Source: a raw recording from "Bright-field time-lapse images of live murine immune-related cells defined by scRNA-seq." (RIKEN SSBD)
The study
The depositors filmed single live mouse cells in bright field, then isolated each with an automated cell picker and profiled it by single-cell RNA sequencing, which gave its type. One set covers three cell lines (T cell, leukemia, hematopoietic progenitor); the other covers primary peripheral blood mononuclear cells (CD4+ T, CD8+ T and B cells).

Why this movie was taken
It is one of many single-cell recordings pairing live images with a sequencing-defined type, and was not chosen for any event. The cell is a primary CD8+ T cell; any other cell in view would be of unknown type. No treatment, stimulus or control is recorded; medium, temperature and substrate are unknown. Greyscale transmitted light, Nikon Ti2-E, 20x objective, one focal plane; there is no reporter, and brightness depends on optical contrast and focus. 30 frames, 1 min apart, 0 to 29 min. The field is 32 x 32 µm, enlarged 4x (bicubic) to 0.08 µm per pixel, so fine detail is limited; contrast is fixed and no frames were dropped or averaged. The crop appears re-centred on the cell in each frame (inferred), so travel across the dish cannot be read.

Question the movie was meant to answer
What do the shape, outline and visible texture of this cell look like over 29 min, and do they change?

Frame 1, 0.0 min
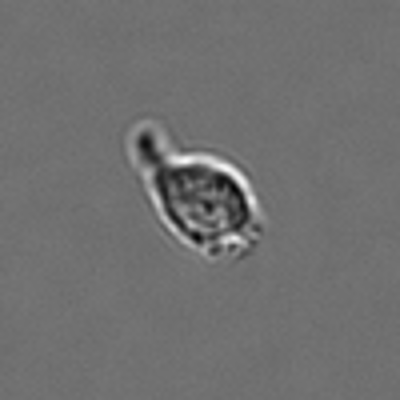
This primary CD8+ T cell is already polarised in the first frame, with two different ends rather than the round outline of a resting, suspended lymphocyte. A small T cell is mostly nucleus, wrapped in a thin rim of cytoplasm and an actin cortex under the membrane. In other studies, migrating T cells push actin-rich protrusions forward while myosin II contracts the rear into a knob-like uropod, and this shape lets them crawl and scan other cells.

Here the body is about 7 µm across and tapers at one end into a narrow, knobbed stalk some 3 µm long, which resembles a uropod. The opposite end carries a scalloped, uneven margin with small dark spots, probably thin ruffles or small blebs, so this is the likely front. One frame cannot prove the direction, and the re-centred crop hides travel. The mottled interior probably reflects mostly nucleus and its chromatin, though without a label I cannot separate it from organelles. The smooth, continuous border along both flanks suggests an intact membrane.

With no recorded stimulus, the movie asks whether this unperturbed cell holds its polarity for 29 min. A stalk that persists while the other end remodels would favour a motile cell; spreading blebs and lost contrast would suggest injury.

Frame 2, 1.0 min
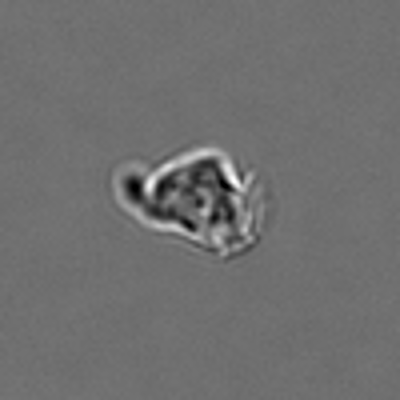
The T cell is crawling while it remodels its front and keeps its rear knob, which makes injury unlikely. Within this minute it has moved about 11–12 µm past the faint grain of the background, within about 25° of straight away from the knob, so the knob trails like a uropod. Passive drift of the whole cell could add to this travel.

The scalloped margin opposite the knob has broadened from roughly 5 to 7 µm into a thin, low-contrast fringe with fine ridges that extends up one flank. This looks like a ruffling lamellipodium, and the separate dark spots seen earlier now read better as ruffle folds than as blebs. Actin polymerisation probably drives it: in other T cells, branched actin nucleated by Arp2/3 builds the leading edge (PMC7028084).

The body has changed from an oval to a wedge, so the cortex and perhaps the nucleus are deforming. The knob is shorter and stubbier, probably drawn in by myosin II, and the front–rear axis has swung about 30°. A turn led by the broadened front would explain this, but passive rotation could contribute. The bright border along both flanks is consistent with intact membrane.

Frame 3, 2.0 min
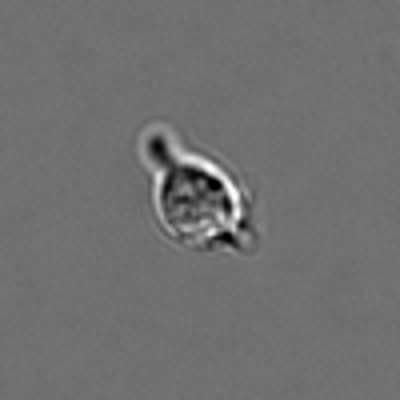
The T cell has pulled in most of its broad front while keeping its rear knob and its pace, so polarity outlasts any single protrusion. It has moved about 12 µm past the background grain in this minute, again away from the knob. The ridged fringe seen a minute ago is reduced to a compact lobe about 2 µm across at one corner of the front, with dark folds at its base and only a faint remnant along the adjacent flank. Probably the branched actin sheet disassembled or folded back faster than it was rebuilt; a small bleb or an out-of-focus ruffle could also explain the rounded lobe.

The body has relaxed from a wedge to a smooth egg, as expected if cortical tension rounds it once the sheet stops stretching it. The knob now stands out again on a distinct neck, so its earlier shortening was a reversible fluctuation or a change in tilt, not steady retraction. The axis has swung back by 30–40°, almost to its starting angle, so the earlier swing was not a lasting turn; a rear pivoting on a weak attachment would also allow it. The sharp border and mottled interior argue against lysis.

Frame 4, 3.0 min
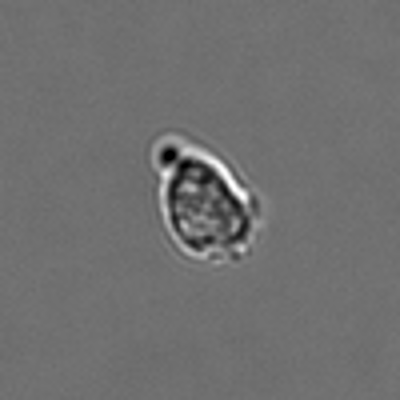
The T cell has swapped its single front lobe for several small protrusions while drawing its rear knob in, so both ends remodel without polarity being lost. The compact lobe is gone, and low-contrast folds or tiny blebs, each about 1 µm, now dot some 5 µm of the front margin. The cell still moves about 10 µm past the background grain, away from the knob. Probably actin assembly is restarting at several sites rather than in one dominant sheet; short-lived blebs from local cortex weakening would look similar.

At the rear, the neck has shortened until the knob sits as a dense round bead against the body, repeating the shortening seen at 1 min. Myosin II contraction could gather it this way, though tilt could also hide the neck. The bright gap between them is probably optical edge contrast, so it does not show the knob pinching off.

The knob keeps its bearing and the body axis changes only about 10°, so front and rear stay aligned with the path. The more continuous dark rim inside the border may reflect a slight focus change rather than reorganised cytoplasm.

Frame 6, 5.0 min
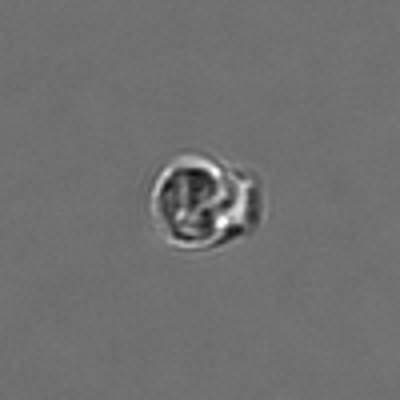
The T cell slows sharply as it loses its rear knob, which suggests that polarity and traction weaken together. Its travel past the background grain falls from 10–12 µm to 4–5 µm in each of the last two minutes. A smooth, round CD8+ T cell in another recording of this set shifts at a similar 5–6 µm per minute, probably by passive drift, so little of this movement need be crawling. Naive T cells on ICAM-1 likewise alternate between fast adherent crawling and slower non-adherent movement (PMC10562802).

By 4 min the bead is gone and the rear is a smooth cap, while the small front protrusions have become a granular, ridged fringe about 4 µm deep. A minute later the body has rounded to about 6 µm, and a curved, dark-edged sheet some 6 µm wide stands roughly 80–90° from that fringe. Probably myosin II drew the uropod in while branched actin collapsed at one site and regrew at another; rolling of a weakly attached cell could also move the front, and the knob could be hidden out of focus.

The heading has changed by only about 20°, so the new sheet has not redirected the cell. The bright groove across the body may be an indented nucleus or a membrane fold. The intact border argues against lysis.

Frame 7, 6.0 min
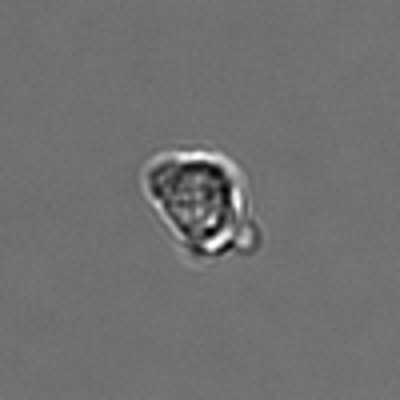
The T cell has withdrawn the broad sheet it showed a minute ago and stretched its body again, without regaining its full pace. It moves about 7 µm past the background grain, toward the side where the sheet stood and away from a blunt, granular corner, so that corner lies at the rear. On the front side, only a round, low-contrast lobe about 2 µm across remains, beside a short folded margin. Probably the branched actin network collapsed and myosin II drew the membrane back. The lobe could be the last of the sheet, a bleb where the membrane left the cortex, or a tilted part of the cell coming back into focus.

The body has gone from round to an asymmetric egg roughly 9 µm long. The trailing corner may hold cytoplasm gathered by cortical contraction, perhaps the remains of the withdrawn knob, but rolling could give the same view. At this slow speed passive drift may account for much of the travel, so the front–rear assignment is only moderately secure.

The bright groove has vanished, which favours a transient membrane fold over a stable nuclear indentation. The body border remains sharp.

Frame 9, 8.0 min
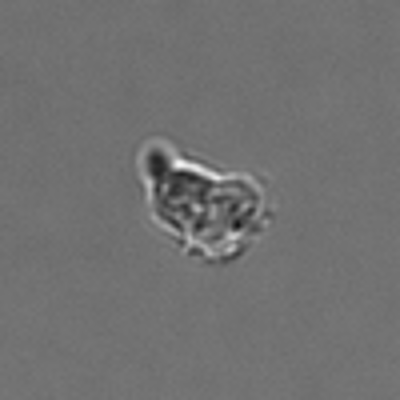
The T cell nearly stalls while compact and then polarises and sets off again, so front–rear shape and fast travel return together. At 7 min the side lobe is gone, the body is a smooth oval about 7–8 µm across with only a faint fuzzy patch on its margin, and the cell has moved just 2–3 µm past the background grain, its slowest minute so far. By 8 min the cell is roughly 11–12 µm long, with a dense knob about 2 µm wide at one end and an irregular, ridged fringe around the opposite side, and it has moved about 11 µm away from the knob.

Probably cortical tension gathered the cell up, then branched actin regrew the front while myosin II squeezed cytoplasm into a uropod. The front half shows lower contrast and bulges beyond a notch in one flank, as if thinning and spreading; a bleb-like bulge is also possible. The knob sits where the granular corner trailed at 6 min and near its bearing at 3 min, so some rear identity may have survived the rounding, unless the cell rolled while rounded. Such rapid recovery of shape and movement argues further against injury.

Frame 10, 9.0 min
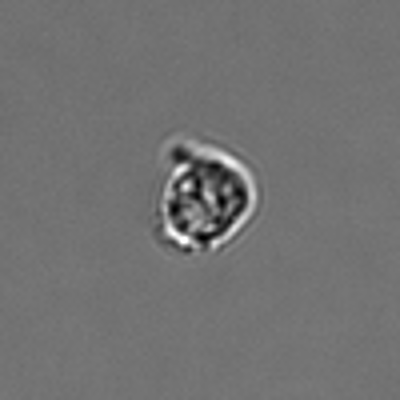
The T cell gathers into a near-round shape yet keeps moving, so a compact outline does not mean it has stopped. It travels about 13 µm past the background grain in this minute, almost directly away from the knob, whereas at 5–7 min it was slow when compact and without a visible knob. The thinned, bulging front half and most of its ridged fringe are gone, and the flank notch has smoothed out. The body is about 6–7 µm across, with only small dark folds left on the margin roughly opposite the knob.

Probably the branched actin sheet disassembled while cortical myosin II pulled the cell into a thicker shape; folds below the focal plane could still give traction, and drift may add to the travel. The stronger internal contrast fits a thicker cell, though a focus shift would look similar. The rear knob has shrunk to a bead about 1 µm wide but keeps roughly its place, so front–rear polarity probably survives this rounding.

Repeated compaction suggests cycles of extension and contraction, but one-minute sampling cannot establish a rhythm. The small gap in the bright border, where a dark fold crosses it, is weak evidence for rupture given the well-contrasted interior.

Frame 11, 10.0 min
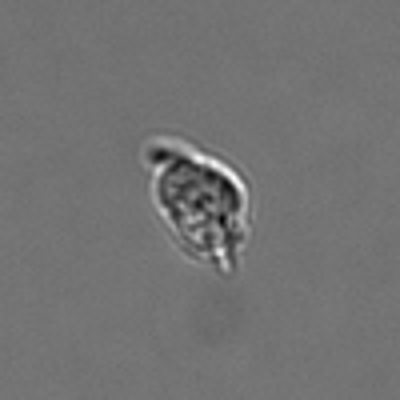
The T cell has stretched out again along its earlier axis while travelling about 12 µm, so its front–rear organisation survived the rounding at 9 min. It now spans roughly 11–12 µm, and the rear knob has re-emerged from a bead to a dense projection about 2 µm long in nearly the same place. The cell moves within about 10° of straight away from it, favouring a trailing uropod over a chance bulge.

The opposite end has tapered and put out a narrow protrusion about 2 µm long, with small dark folds along the adjacent flank. This end points along the path and therefore leads. Probably actin assembly restarted there while myosin II kept the rear narrow. The protrusion could be a thin sheet seen edge-on or a filopodium-like spike; its place at the advancing end makes a retraction fibre unlikely.

The interior has lost contrast, as expected if the elongated cell is thinner, although refocusing could do the same. The border gap at 9 min now reads better as a fold near the new protrusion than as rupture.

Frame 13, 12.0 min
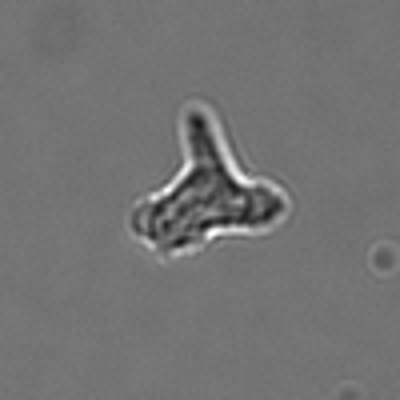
The T cell splits its front into two lobes while its uropod lengthens and it keeps crawling, by about 15 and then 12 µm in these two minutes. At 11 min it was still a simple front–rear cell: the knob had grown to about 4 µm, and a thin, ridged fringe had replaced the narrow protrusion opposite it, as expected if that protrusion was a leading sheet seen edge-on.

By 12 min the rounded body has become a tripod some 12 µm across, with a tapered stalk about 5 µm long behind and two blunt arms to either side of the path. One arm has a folded, scalloped margin; the other is smoother. Probably actin assembly broke into two centres pushing apart, while myosin II kept the stalk narrow. The concave borders between arms suggest the cortex is under tension, perhaps with the tips attached, though contraction alone could indent them.

The nucleus has probably deformed too, since little room remains for a round one. In neutrophil-like cells, such split fronts compete until one begins to retract (PMC10150694), but neither has withdrawn here yet.

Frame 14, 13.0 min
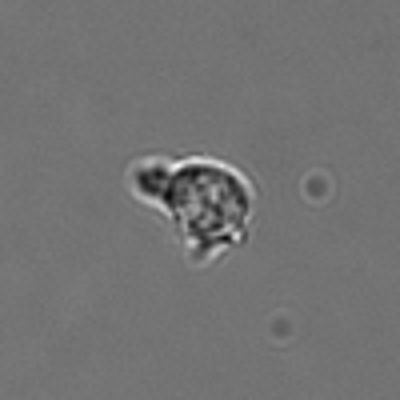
The T cell has resolved its split front by gathering both arms into one rounded body, and it crawls more slowly while doing so. The tripod is now a compact body about 6 µm across, with a dense knob some 3 µm long on one side and a small folded sheet or ruffle about 90–110° away around the margin. Probably actin assembly failed in one or both arms while myosin II pulled in the cortex. The knob most simply is the stalk, shortened and swung about 60°, but a retracting arm could look the same.

Two specks now confirm the travel: they keep their spacing and shift exactly with the background grain while the cell moves about 8 µm past both, down from 12–15 µm in each of the two minutes before. The path lies within about 30° of straight away from the knob, which supports it as the trailing uropod. In other work naive T cells crawl at a mean of about 8 µm per minute on ICAM-1 with CCL21 (PMC4086949), though drift of this cell could still contribute.

Interior contrast barely changes, so whether the nucleus has rounded up cannot be told.

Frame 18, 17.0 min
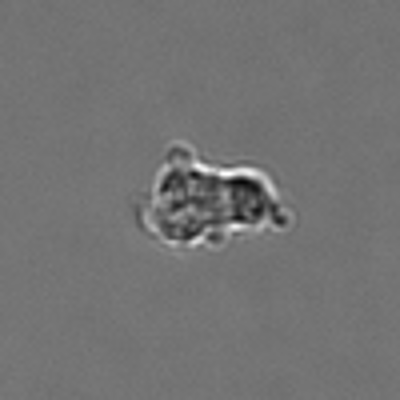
The T cell keeps travelling while rebuilding its shape, so rounding up does not stop it. From 13 to 16 min it moves about 7, 8 and 10 µm per minute past the two specks and veers by roughly 55–60°. The specks keep their spacing even after the cell passes across one, and the background grain shifts with them, so they are a fixed reference, though rolling or drift could add to crawling.

The knob shrinks to a small cap by 14 min. A granular fringe grows at 15 min but is gone by 16 min, leaving a smooth, nearly round cell. Travel was largely away from that fringe, so ruffles alone do not always mark the front.

By 17 min the cell spans about 11 µm, with a wide part, a narrower dense part tipped by a small knob, and 1–2 µm side lobes, perhaps blebs. Myosin II contraction is probably squeezing cytoplasm and perhaps the nucleus through the waist. Both specks have left view, but the grain shows about 14 µm of further travel, toward the side of the dense part. That part probably leads and the wide part trails, so its small knob need not be a uropod.

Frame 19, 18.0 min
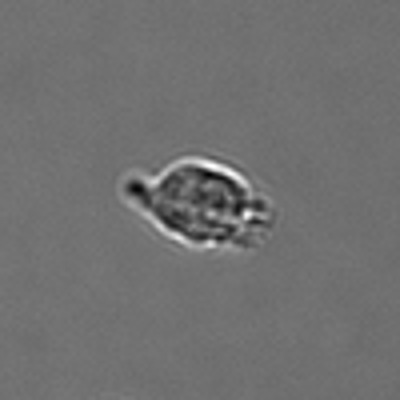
The T cell has gone from a waisted, many-lobed shape to a simple front–rear one, and the same side still leads. The waist and side lobes are gone, leaving a smooth oval body about 7–8 µm long. A dense knob on a short neck now projects from the formerly wide end, while a ridged fringe about 2 µm deep occupies the end that carried the small knob. The cell moves about 19 µm past the background grain, almost directly away from the new knob, so the fringe advances and the knob trails.

Probably the fringe is an actin-rich leading edge and the knob a uropod gathered by myosin II from the wide end or one of its side lobes, making the whole cell about 12 µm long. The small knob at 17 min was then more likely an early front protrusion than a uropod. A half-turn of the whole cell would also place the knob here, but the path changed by only about 30°, which makes that less likely; one-minute sampling cannot exclude it.

Losing the waist means any squeezing was brief, or only a fold between lobes. The step is fast for crawling, so drift may add to it.

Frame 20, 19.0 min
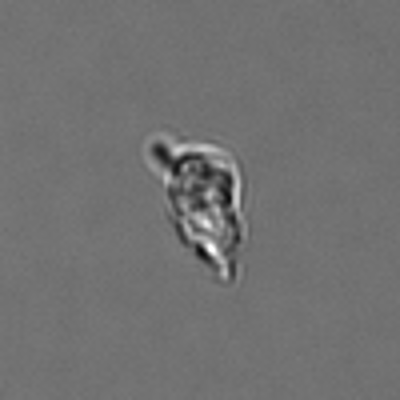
The T cell keeps the front–rear polarity it set up a minute ago, while its front lengthens and swings by about 50°. The knob persists at about 2 µm and turns only some 20–35°, so the cell has bent around its rear rather than rotated as a rigid object. That favours steering led by the front, with the knob acting as a uropod, although tilting or pivoting on a weak attachment could contribute.

The 2 µm ridged fringe has become a tapering, folded extension about 5 µm long that ends in a narrow tip. The cell moves about 14 µm past the background grain, away from the knob and broadly toward this extension, so it lies at the front. Probably branched actin pushed a thin sheet forward, and its edges then folded or curled; travel in this direction makes a strand being pulled back at a rear end unlikely.

The dense, mottled material now fills roughly the 5–6 µm nearest the knob, so the nucleus probably lies there, behind thinner cytoplasm. Total length stays near 12 µm, so the body narrowed as the front grew.

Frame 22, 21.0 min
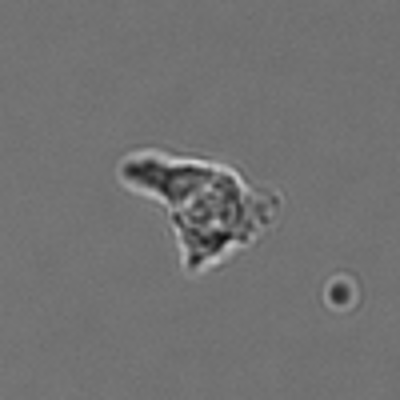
The T cell keeps its uropod and crawls fast, by about 15 and then 16 µm in these two minutes, while trying out more than one front. By 20 min the tapered extension has gone and the body is a plump oval of about 7 µm, with a narrow folded sheet along the side opposite the bent knob and facing the path. By 21 min a thin, granular fringe reaches about 3 µm from one flank, some 70° round from the old tip, and a dense, tapered corner stands on another side.

The recent path points toward the dense corner rather than the fringe, so the corner is the likelier front and the fringe a side protrusion. Probably branched actin is assembling at both, though the fringe could be a ruffle left behind as the body moves on.

The rear knob has thickened into a stalk about 4 µm long that blends into the body and lies about 45° off the line of travel. Myosin II may be squeezing cytoplasm into it, or the rear may be stuck while the body advances. A round particle has come into view ahead of the cell and to one side, as expected from this movement.

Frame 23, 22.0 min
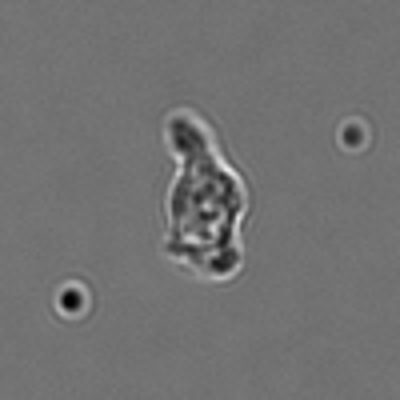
The T cell has dropped its side fringe and drawn itself into one long front–rear axis, with the uropod trailing as it crawls away from it. The granular fringe is gone, leaving a body about 5 µm wide and 13 µm long overall. The thick stalk has become a knob on a defined neck and has swung about 45–50° into line behind the body, as expected if the advancing cell pulls its rear round.

The opposite end now carries a blunt, folded margin and a dense lobe about 2 µm across. Probably actin assembly won out here, near the dense corner seen at 21 min; the lobe could also be a bleb or a thick ruffle.

Two particles are now in view. The paler one matches the particle of a minute ago in contrast, and it shifts with the background grain while the cell moves about 12–13 µm past both, within about 20° of straight away from the uropod. Naive T cells crawling on ICAM-1 average about 14 µm per minute (PMC10562802), so crawling can account for this speed, though passive drift may contribute.

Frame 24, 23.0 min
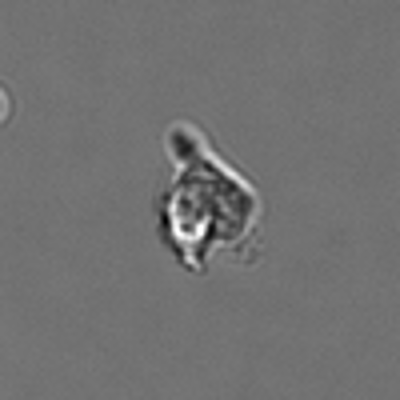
The T cell keeps its uropod and its fast pace while its single front divides into two unequal parts, much as it did at 12 min. The knob still points the same way but is slimmer. At the other end, the blunt margin and dense lobe have given way to a folded, pointed protrusion and a broader lobe beside it with a faint fringe. The cell shortens from about 13 to 11–12 µm and widens from about 5–6 to 8 µm. Probably actin assembly now pushes at two sites, while the straight flank from knob to lobe suggests a cortex under tension.

The bright-rimmed oval above the pointed tip could be a cupped membrane fold or a thick part tilted out of focus; it need not be the nucleus.

One particle remains, at the field edge, where the darker of the earlier two should be if it stayed with the background grain. Both give about 17 µm of travel in this minute, almost directly away from the uropod, so the knob trails. That is faster than the average of crawling naive T cells, so some drift may add to it.

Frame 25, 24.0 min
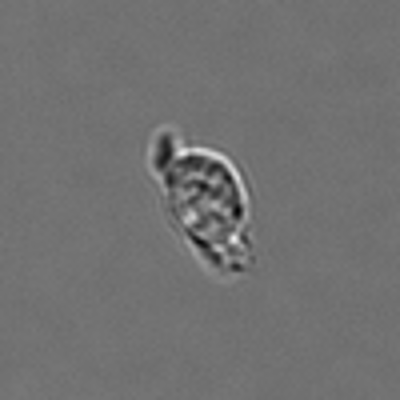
The T cell has resolved its divided front into one leading end and kept its uropod, the same outcome as after the 12 min split but without rounding up. The pointed protrusion and the broad fringed lobe have given way to a single folded margin about 2–3 µm deep, lying between their former positions, so they may have merged rather than one simply winning. Probably actin assembly became concentrated there while cortical tension smoothed the flanks, narrowing the cell from about 8 to 6 µm and lengthening it to roughly 13 µm.

The dense knob, about 3 µm long, now bends at the body's rear corner and has swung some 35–40° on its neck, which suggests a flexible neck or a pivoting attachment. The cell nevertheless moves about 14 µm past the background grain, with the single margin in front and the knob behind, so the split delayed it little.

The bright-rimmed oval has vanished, favouring a transient fold or tilted region over the nucleus. Coarse mottling now fills most of the body behind the front, probably a nucleus in better focus.

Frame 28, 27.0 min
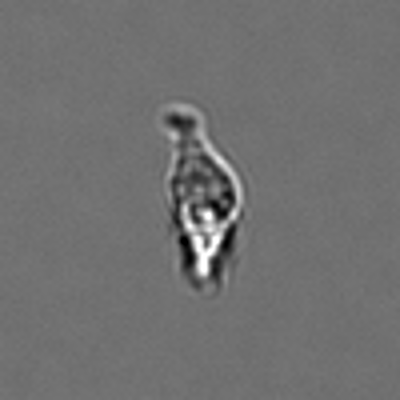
The T cell keeps its uropod while rebuilding its front about every minute, crawls fast, and is now stretched to about 15 µm, its longest shape so far. It moves about 19, 16 and 16 µm past the background grain in these three minutes. The single folded margin of 24 min did not last. By 25 min a thin, faint sheet spreads along one side of the front, beside a narrow spike. By 26 min these have given way to a folded margin on a wedge-shaped body. The front has swung roughly 30° overall and the path has curved by about 35° the same way, which supports steering by the front. Probably actin assembly shifted sideways around the leading edge, with the body following.

At 27 min the front is an extension about 5 µm long, with a forked bright ridge between dark flanks. Its edges have probably curled up or lifted out of focus, bending light strongly, so the contrast need not mean dense material. It points along the path, which argues against a strand at a retracting rear.

The dense knob has persisted since 18 min and now trails on a longer, tapered neck, consistent with myosin II keeping the rear narrow. Drift may add to the speed.

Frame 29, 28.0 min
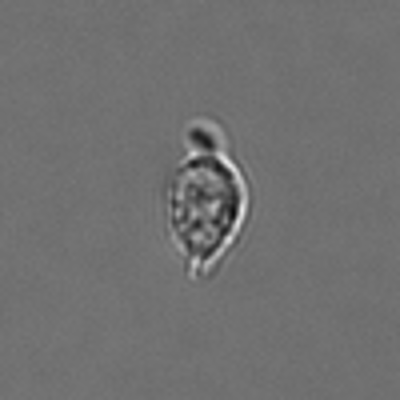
The T cell has pulled in most of its long front extension and shortened its rear neck, yet it keeps travelling and its front–rear axis holds. Overall length falls from about 15 to 12 µm, and the body becomes a smooth teardrop roughly 9 by 6 µm. Probably the leading actin sheet disassembled or folded back while cortical myosin II gathered the cell in. The cell still moves about 18–19 µm past the background grain, almost straight away from the knob, so this contraction belongs to crawling rather than to a stop, though drift may add to the speed.

The forked ridge and dark flanks vanished within a minute, which favours curled or lifted membrane over dense material. Only two short prongs, about 1–1.5 µm long, remain at the tapered tip. This tip leads, so they are more likely remnant folds of the front than retraction fibres.

The dense knob now sits directly on the body, as in earlier reversible shortenings. Its blurred outline suggests it is tilted or raised off the substrate, as uropods often are in other T cells. Coarse mottling inside a dark rim fills the body, probably the nucleus rounding up, though focus may contribute.

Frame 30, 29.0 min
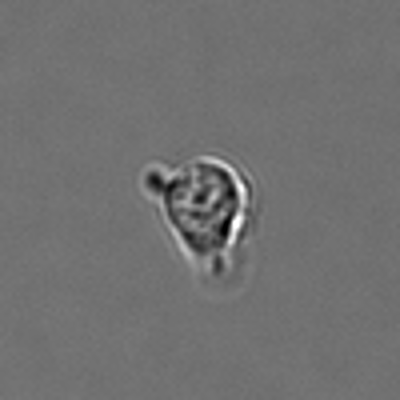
The T cell has rebuilt a thin front at its tapered end while its uropod swings to one side, so it finishes the movie still remodelling and still moving. A faint, rounded sheet about 3 µm deep and 4–5 µm wide now surrounds that tip and appears to continue weakly up one flank. It replaces the two prongs. The cell has moved about 16–17 µm past the background grain, toward this tip, so probably branched actin has spread a flat lamellipodium at the leading end, with the small dark spot at its base a fold; its smooth outline would also fit a bleb.

The knob has moved about 60–65° around the body while the front shifted little, so the cell did not rotate rigidly. The path stays toward the front rather than opposite the knob, so the uropod has swung out of line without yet turning the cell.

Across 29 min, the front repeatedly forms and collapses within minutes, whereas the knob persists throughout the last 11 and usually trails. The well-contrasted interior and largely sharp border favour a living, motile cell, although one unlabelled recording cannot show what drives it or how much drift adds.

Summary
This CD8+ T cell behaves like a crawling lymphocyte: its front forms and collapses within minutes, while a dense knob, probably a uropod, lasts longer and trails. In other T cells, branched actin pushes the front and myosin II contracts the rear; neither was labelled here. The faint background grain, which shifts with specks where specks are in view, shows the cell moving about 12 µm per minute on average and some 330 µm net, including any passive drift.

The cell starts polarised (0 min) and moves 10–12 µm per minute as it spreads and withdraws a ruffled front. It loses its visible knob by 4 min, slows to about 2–7 µm per minute, and rounds at 5 and 7 min. At 8 min it regains a knob and speed together, gathers up at 9 without stopping, and stretches along its earlier axis at 10. Its front splits at 12 min and resolves by 13, and travel falls to 7–10 µm per minute until 16. A waisted shape at 17 min gives way to a clear front–rear axis at 18, and the knob then persists to 29 min while the cell moves 12–19 µm per minute. The front divides again at 23 min, stretches the cell to about 15 µm at 27, retracts at 28, and forms a thin sheet at 29.

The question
The movie answers clearly for shape and outline, and partly for texture. The cell switches among knobbed ovals (0, 29 min), near-round or egg-like forms (5–7, 9, 16 min), a tripod (12 min) and elongated forms (22, 24, 27 min), with length ranging from about 7 to 15 µm. Its outline alternates between smooth flanks and ruffled, lobed or thin, sheet-like margins, often within one minute.

The interior stays mottled, probably reflecting mostly the nucleus. Its contrast rises and falls about twofold, for example stronger at 9 min and weaker at 16, without a steady trend or clear coarsening; cell thickness and focus could explain this. The single focal plane and lack of label prevent separating nucleus, organelles and membrane folds.

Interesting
1. Travel slows while the knob is lost (3–7 min) and recovers when it returns near its old bearing at 8 min, suggesting that rear polarity and traction are linked and that some polarity memory survives. Naive T cells on ICAM-1 alternate between adherent crawling at about 14 µm per minute and slower non-adherent movement (PMC10562802). Confidence is moderate, since the cell also moves 8–10 µm per minute at 15–16 min without a clear knob. Interference reflection imaging of contact with labelled myosin II, with and without ROCK inhibition, would test this.

2. The front splits at 12 and 23 min and returns to one axis within a minute, first with rounding and then without. Competing fronts are known in neutrophil-like cells (PMC10150694), but here the path turns by only about 10–25° afterwards. Confidence is moderate for the shapes and low for the mechanism. An actin reporter, Arp2/3 inhibition and faster imaging would show whether splits precede turns.

3. The path keeps one general direction for 29 min, with the knob usually within about 30° of directly behind. This could be persistent migration, perhaps along a cue, with drift added: a smooth, round CD8+ T cell in another recording of the set shifts 5–6 µm per minute, whereas another CD8+ T cell from this plate barely moves in its final minute, when rounded. Confidence is moderate for crawling and low for a cue. Full-field tracking with dead cells and surface-fixed beads, repeated after rotating the plate, would separate these.

